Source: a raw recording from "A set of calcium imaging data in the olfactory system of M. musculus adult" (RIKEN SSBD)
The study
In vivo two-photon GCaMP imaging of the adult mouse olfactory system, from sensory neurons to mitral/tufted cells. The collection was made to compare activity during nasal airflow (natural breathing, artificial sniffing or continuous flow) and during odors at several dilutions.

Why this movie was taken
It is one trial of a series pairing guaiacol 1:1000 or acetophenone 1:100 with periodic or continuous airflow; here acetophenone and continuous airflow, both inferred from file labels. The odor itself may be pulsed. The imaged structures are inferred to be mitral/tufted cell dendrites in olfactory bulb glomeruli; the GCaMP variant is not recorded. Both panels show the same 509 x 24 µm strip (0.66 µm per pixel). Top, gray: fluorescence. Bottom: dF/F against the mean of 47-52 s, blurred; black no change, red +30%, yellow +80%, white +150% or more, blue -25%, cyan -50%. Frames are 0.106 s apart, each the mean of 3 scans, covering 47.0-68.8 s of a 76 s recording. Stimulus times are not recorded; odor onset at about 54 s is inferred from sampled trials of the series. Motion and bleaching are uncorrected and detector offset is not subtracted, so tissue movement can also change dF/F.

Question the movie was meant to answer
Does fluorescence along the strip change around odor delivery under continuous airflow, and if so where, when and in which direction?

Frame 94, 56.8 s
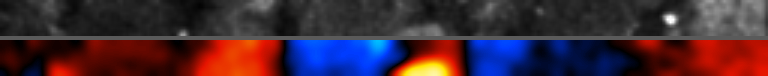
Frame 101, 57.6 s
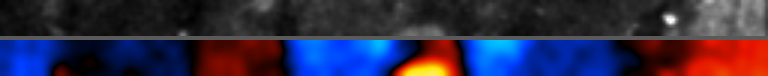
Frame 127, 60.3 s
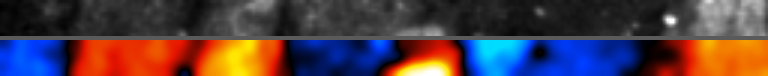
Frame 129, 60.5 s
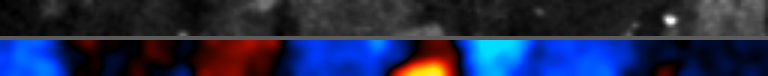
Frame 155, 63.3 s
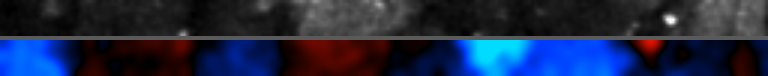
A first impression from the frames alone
Suppression that starts during the odor, outlasts it by at least 8 s and shows no clear recovery. Seen: the three glomeruli fall below baseline at 56.8-57.6 s, reach about 25-45% low (50% or more in one core) and stay nearly flat to 68.8 s, although the bursting ends near 60.5 s and other glomeruli return to or above baseline. Going below baseline requires loss of pre-odor tonic calcium or added inhibition, and adaptation of the odor response alone would stop at baseline. Flatness through several later pulses suggests input is cut off or the indicator is near its calcium-free floor. Inference: candidates are sensory-neuron depolarization block or adaptation that also removes tonic firing, lasting presynaptic GABA-B/D2 inhibition, or a mitral-cell afterhyperpolarization.

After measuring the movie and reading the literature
Strongly driven glomeruli stay dark after an odor
In one living mouse, the three odor-processing units that acetophenone drove most continuously fell 20-45% below their resting calcium signal and stayed there to the end of both acetophenone trials; in the one trial that could test it, two of them showed no detectable response to artificial sniffs and the third only began to recover.

First, what is missing. No sensory-terminal or glutamate signal, receptor blocker or blank trial exists in these files, so where and how the suppression arises is untested. The sniff test below rests on one trial and was not clean: weaker losses of sniff following appear in other glomeruli.

The observation holds. Acetophenone drives three glomeruli (A, N, W) into one fused surge, peaking at +108 to +141%, while L, M and R follow each odor pulse separately. The three decline while pulses continue, cross baseline at 56.4-57.0 s, and lie at -30, -46 and -25% at 63-66 s. Movement, bleaching and clipping do not explain this. The scan averaging and blur cannot either; the excerpt's end makes the duration a lower bound.

It occurs in 3 of 3 glomeruli in 2 of 2 acetophenone trials, and in none of the three in 3 guaiacol trials, although guaiacol strongly excites W in separate pulses. Across 35 glomerulus-trial pairs, all 6 with a fused start end below -20%, against 1 of 29 others staying below -10%. That exception, R after guaiacol in trial 95 at -20%, shows that lasting lows are not exclusive to acetophenone or to fused responses.

Trial 92, with periodic airflow, asks whether these glomeruli still respond to air. In the last window N shows 0.8% where 6.7% would be expected from its brightness alone; A is at noise but was weak before; W is back to 6.1% of an original 10%. R and C keep following, so air still moves. But M briefly lost sniff following, and after guaiacol C and R lost about half, C while brighter than at rest. Loss is graded, and bulbar circuits may contribute.

I favour lost sensory input after strong continuous drive (about 60%). Resting activity depends partly on airflow-driven sensory firing, suppressed calcium usually accompanies reduced glutamate, and long habituation has been traced to the periphery. Evidence that output adapts more than input speaks against a purely peripheral account. Presynaptic GABA-B/D2 inhibition and postsynaptic inhibition remain open, as the first reader listed.

The nearest paper opened, PMC8059884, has strong adaptation and reduced glutamate with suppressed calcium. What is left as new is the long drop below rest after strong excitation, with near-absent sniff following in one clear glomerulus. The probable source and two close papers could not be read, and the source may already plot these traces.

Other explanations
1. Lasting presynaptic GABA-B/D2 inhibition within the glomerulus, about 18%. For: local, follows strong drive; literature says such inhibition is largely intraglomerular. Against (inference): must remove nearly all sniff input for over 8 s.
2. Postsynaptic: mitral/tufted afterhyperpolarization, recurrent or granule-cell inhibition, or block, about 14%. For: the recording is postsynaptic; C shows reduced sniff following with raised calcium in trial 95. Against: near-total loss in N.
3. Lateral inhibition between glomeruli, about 5%. For: C in the main movie and N under guaiacol dip from odor onset. Against: here the drop follows strong excitation in the same place.
4. Artefact, about 3%. Against: stable spots, neighbours near or above baseline, repeat in 92, selective sniff loss in the same frames.
Indicator floor: a low-calcium indicator could hide small residual sniff responses in N and A. This does not explain the drop but would overstate the silence; not tested.

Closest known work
Nearest opened: PMC8059884 (opened), glutamate and calcium in mitral/tufted glomeruli. Same: strongly adapting input at higher concentration; suppressed calcium usually with suppressed glutamate, possibly sensory-neuron adaptation. Left as new here: a strongly excited glomerulus that overshoots below rest for over 8 s, with sniff following at or near noise (shown in one trial). Passages only were read.
- PMC4585128 (opened): 30 s odor lowers later responses for minutes, traced to the periphery. Differs: evoked responses, not resting level or airflow following.
- PMC8474650 (opened): output adapts more than input; counts against a purely peripheral account. Rare off-increase followed by suppression (2/500).
- PMC13116878 (opened): resting glomerular activity depends partly on spontaneous and airflow-driven sensory firing; no post-odor loss in passages read.
- PMC7335155 (opened): intraglomerular GABA-B; not post-odor silence.
- PMC7378796, PMC3610170, PMC11908152, PMC4672005 (opened): sniff locking, habituation, concentration, adaptation; this after-effect not in passages read. PMC6325062 (opened): no match.
- Not readable: PMC6666444 (Lecoq 2009), PMC3761593 (Patterson 2013); either could contain it.

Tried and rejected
- Bleaching, drift, defocus, display clipping: rejected.
- Averaging (3 scans per frame), 4 um blur of the colour panel, strip crop and the 47-68.8 s excerpt: averaging and blur cannot create a drop confined to three glomeruli, and neighbours show 0.6 s sniffs in the same averaged frames; numbers come from the gray panel, not the blurred one. The excerpt does hide recovery after 68.8 s, so duration is only a lower bound. A narrow plane cannot exclude a small axial shift, but structural spots are stable.
- Airflow failure: rejected, R and C follow sniffs.
- 'Sniff loss is confined to the three': rejected; M transiently, C and R partly.
- 'No sustained low after guaiacol': rejected; R in trial 95.
- 'Peak drive alone predicts the drop': rejected; R and W reach +76 to +104% with guaiacol and return to within 10% of rest in trials 93-94.
- Sniff loss cannot be tested in the main movie (continuous air). Registration crop 290-420 failed there.

